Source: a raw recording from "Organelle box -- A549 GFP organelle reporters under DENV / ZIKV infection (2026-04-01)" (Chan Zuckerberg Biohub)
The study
Live A549 human lung adenocarcinoma cells, each well carrying one GFP-tagged organelle marker (SEC61B, TOMM20, EEA1 or CLTA), were filmed every 6 h on a spinning-disk confocal. Wells were uninfected or given dengue or Zika virus, two wells each.

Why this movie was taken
It is one uninfected control field (well A1) among 53 SEC61B fields: 18 uninfected, 18 dengue, 17 Zika. The collection allows organelle appearance to be compared with and without virus; this field was not chosen for any event. Left panel: GFP-SEC61B, marking endoplasmic reticulum, as a maximum projection that may not span the full cell depth (gamma 0.7, fixed contrast, brightest parts can saturate). Right panel: label-free phase of the same field, one plane, reconstructed from brightfield. Scale 0.352 µm per pixel. Only 4 frames, at 0, 6, 12 and 18 h after the first; filming began a few hours after virus was added to the infected wells, exact delay not given. No channel reports infection, and the predicted nucleus and membrane channels are not shown. Cells can move, divide or detach unseen between frames. Bleaching, drift and focus are uncorrected. Fields of one well may overlap and are not independent replicates.

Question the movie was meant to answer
Without virus, do the ER signal, cell shape and cell number or arrangement change over 18 h, and if so how?

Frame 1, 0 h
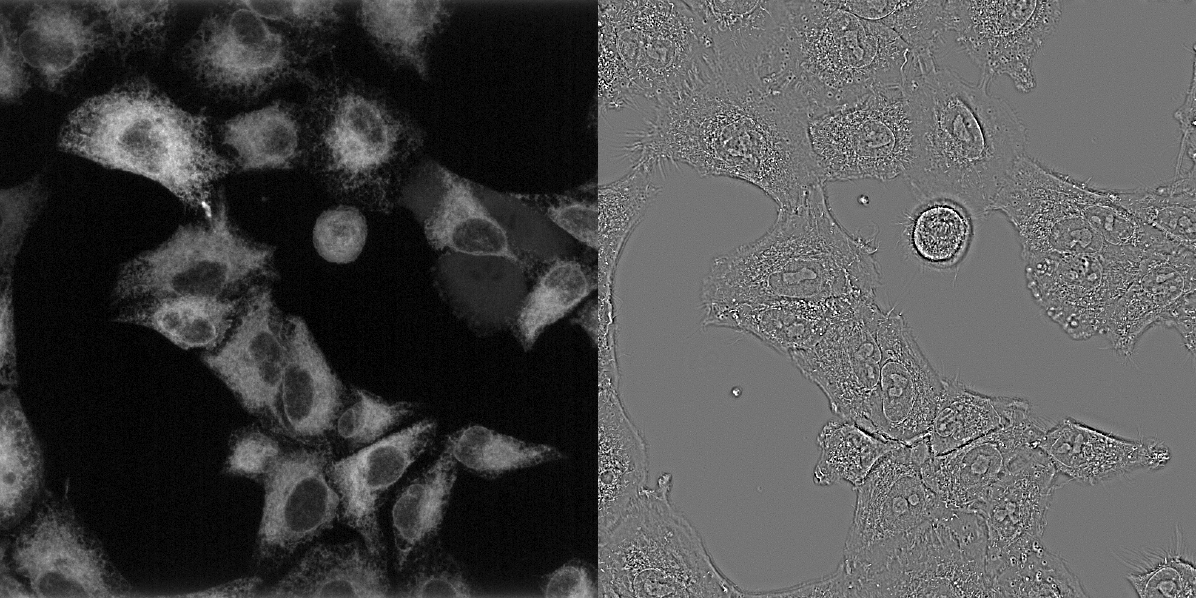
These A549 cells carry GFP on SEC61B, a small tail-anchored subunit of the translocon, the channel that passes new secretory and membrane proteins into the endoplasmic reticulum. The marker therefore outlines one continuous membrane system: nuclear envelope, dense perinuclear ER and the peripheral network that reaches toward the cell edge. Dengue and Zika viruses are known to build replication compartments from ER membrane [PMC8041242], so this uninfected field shows how much the ER and the cells change by themselves over 18 h.

The culture is now subconfluent: spread cells joined in islands and strands cover about 60% of the field, around open substrate they could migrate or divide into. Most cells have an ordinary ER layout, with SEC61B rimming dark nuclei and thinning into a lacy network where the cytoplasm flattens. Two cells in the right-hand island are different: their faint, even signal fills the nucleus as strongly as the cytoplasm, dips only at nucleoli and shows no rim. Weakly expressed SEC61B would still draw an ER, so these cells probably contain soluble GFP without the membrane anchor. One cell has rounded up to about 20 µm, keeping thin fibres to the substrate, and its SEC61B shows no clear nuclear void. That fits mitosis, when the envelope merges into the ER, but a detaching cell could look similar. At least two spread cells have lobed or two-part nuclei, so nuclear irregularity exists here without virus.

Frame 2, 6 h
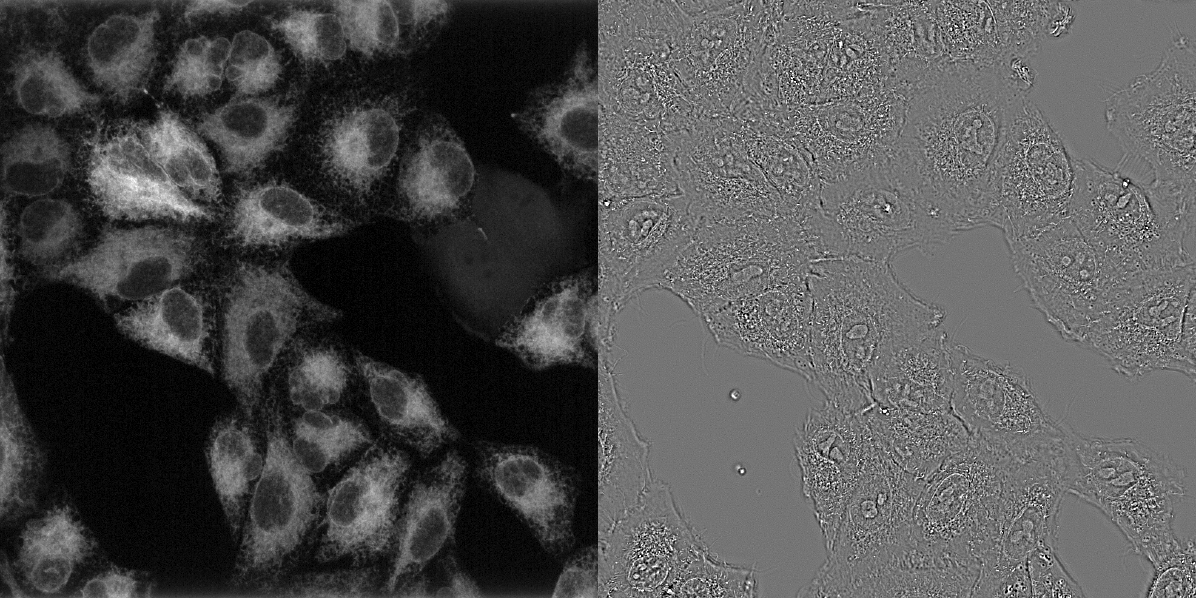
The uninfected cells are filling the open substrate, as a growing, motile epithelial culture would, and now cover about three quarters of the field. The upper group and the central strand, joined only by a narrow bridge at 0 h, now form a broad sheet, and cells have filled the upper third or so of the gap on its left. More SEC61B-rimmed nuclei are in view, probably through division as well as migration from outside the field.

Where the single brightest cell stood, two similarly bright cells now lie pressed together. The pair carries nearly the same total SEC61B signal as that one cell did, which fits two daughters sharing its tagged protein, although the division itself went unseen. The rounded cell is gone from its place; it may have divided and respread or detached, so its fate does not settle the earlier mitosis reading.

The ER keeps its rim-to-lacy-network layout through this rearrangement. Nuclear rims look crisper in many cells, but focus could explain that. Lobed nuclei persist. The faint patch on the right still holds two nuclei in phase, and its cells have spread, so they are living, attached members of the sheet although no ER pattern shows in them.

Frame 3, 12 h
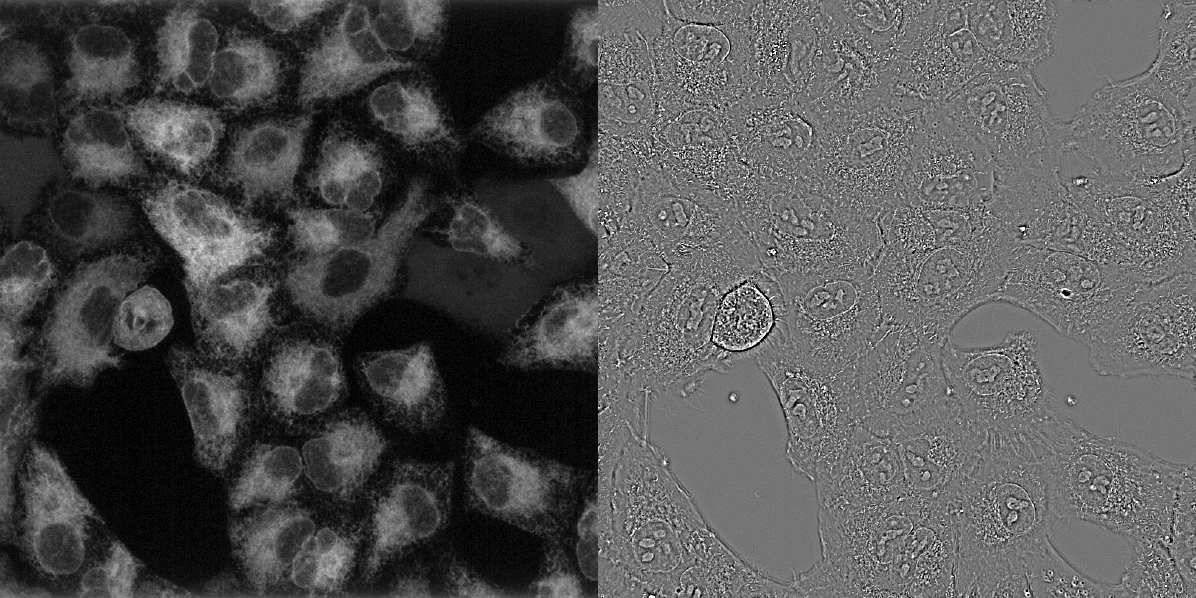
The uninfected sheet keeps closing over open substrate and now covers nearly nine tenths of the field. The bay between the central strand and the right-hand island, which already touched the upper group at 0 h, has lost about half its area as cells fill it from its inner end, and cells have advanced into the gap on the left. More nuclei are in view again, so division and inward migration probably both contribute.

One cell beside the left gap has rounded up to about 23 µm with a sharp phase outline. Its SEC61B fills the cell body and lines its edge, but no smooth nuclear rim remains; irregular dark patches are separated by thin bright lines beside a bright central zone. This fits mitosis: in other human cells ER membrane is excluded from the metaphase spindle and sheet-like ER moves away from the centrosomes [PMC13337110]. Without a DNA label the stage is uncertain and early detachment is possible.

The bright pair is no longer pressed together. The two brightest cells of the field lie nearby and may be the same ones moving apart, but six hours is too long to be sure.

Spread cells keep the rim-to-network ER, often densest on one side of the nucleus. Lobed nuclei remain part of the uninfected baseline, as do the evenly faint cells, with another now at the left edge of the field.

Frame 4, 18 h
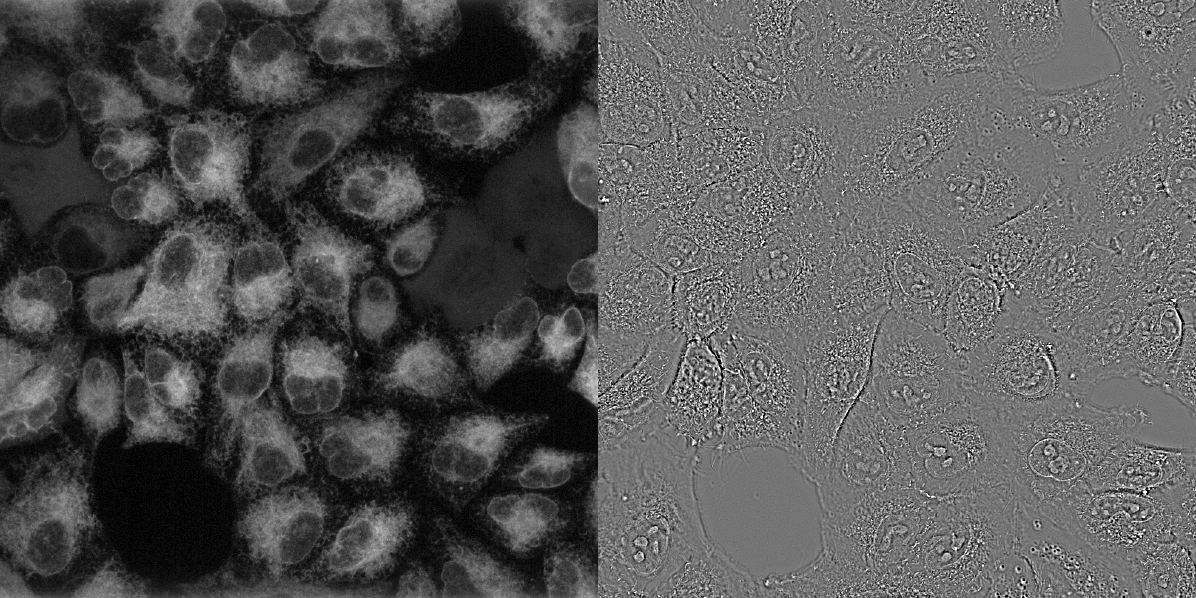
The uninfected cells have nearly closed their monolayer, now covering about 94% of the field. Cells occupy the upper part of the left gap, leaving a smaller, rounder opening with a smooth, concave edge, perhaps held under actomyosin tension; epithelial cells elsewhere favour purse-string closure at concave edges [PMC12527913]. The right-hand spaces have also shrunk. Nuclei rise from about 40 to 50, so each cell holds roughly a tenth less area, and several are compact with sharp phase borders, as expected from crowding or recent division.

The rounded cell is gone, and two compact cells lie side by side close to its place, one with a SEC61B-rimmed nucleus. They could be daughters, one with its envelope rebuilt, which would fit mitosis, but one may instead be the flat neighbour seen earlier, and the division went unseen.

The faint patch on the right now holds three nuclei in phase instead of two, so such a cell may have divided.

ER organization persists: dense membrane often sits on one side of the nucleus, in some cells against an indented or lobed face, with lacy network beyond. That dense side probably surrounds the centrosome, near which ER sheets gather in interphase [PMC13337110], and the Golgi; neither is labelled here. Multilobed nuclei are conspicuous. Over 18 h, cell number and packing changed far more than ER layout, so irregular nuclei or one-sided ER alone would not indicate infection.

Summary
SEC61B reports the continuous ER of these uninfected A549 cells: the nuclear envelope, the dense membrane around it and a lacy peripheral network. At 0 h the cells formed islands and strands around open substrate. One rounded cell had no clear nuclear void. By 6 h the upper group and central strand had become a sheet, and a bright pair, possibly sisters, lay where one bright cell had been, with about its total signal. By 12 h the bay beside the right-hand island, which touched the upper group from the start, had halved. Another cell had rounded up, its ER filling the body and edge around irregular excluded patches, as expected in mitosis. By 18 h that cell was no longer rounded, the monolayer was nearly closed and the left gap had shrunk to a smooth-edged opening. Division and migration probably both filled the space, but no division was seen to completion. Throughout, spread cells kept their rim-to-network ER, so the culture expanded without large-scale ER reorganization.

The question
The movie answers this largely for number and arrangement, partly for ER signal. Nuclei rise by eye from about 30 at 0 h to about 50 at 18 h, a rate that division alone could supply with a doubling time near 24 h, while cover rises from about 62% to 94% of the field. Cell shape changes modestly: spread area per cell falls only about a tenth (roughly 920 to 840 µm²), some cells become compact, and rounding appears at 0 and 12 h. ER layout is broadly stable, although lobed nuclei and one-sided dense ER become more conspicuous. Mean SEC61B signal over cell-covered area stays within about 8% of its starting value and saturation is negligible; bleaching, focus and cell turnover are uncorrected, so this is not a per-cell measure. Three other uninfected fields, one from the same well, also fill in and keep ordinary ER. In contrast, one dengue and one Zika field develop compact, very bright ER masses beside nuclei by 12–18 h, as reported for flavivirus replication compartments [PMC10754076]; nothing of that kind appears here. These are single infected fields, so the contrast is illustrative.

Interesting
1. Multilobed nuclei, often with dense ER against the indented face, stand out most at 18 h, and other uninfected fields have them too. They could reflect mitotic errors, imaging stress, tagged-protein expression or a centrosome pressing on the nucleus. The shapes are clear; a true increase is only moderately likely, because fine detail also sharpens from 0 to 18 h in this and other uninfected fields. Count them with DNA, lamin and centrosome labels, including unimaged and untagged cells.

2. Broad, faint cells show even signal without an ER rim or network in every frame. It fills the nucleus as strongly as the cytoplasm and spares nucleoli, so soluble GFP cut off from its membrane anchor is more likely than weak expression or autofluorescence. The trait seems inherited: in another uninfected field one faint cell is replaced by two adjacent faint cells at 6 h, and here the right-hand patch goes from two nuclei to three. I am confident of the pattern, moderately of the cause. Compare with parental cells, and blot for free GFP or sequence the tagged gene in sorted faint cells.

3. The left gap becomes rounder while still shrinking at 18 h, suggesting tension from an actomyosin cable, although crawling cells could also shape it. This is speculative. In MDCK cells, concave edges carry ER sheets and convex edges ER tubules [PMC12527913], so the ER along this edge could be tested too. Film actin, myosin and ER every few minutes, then cut the edge by laser or inhibit myosin.

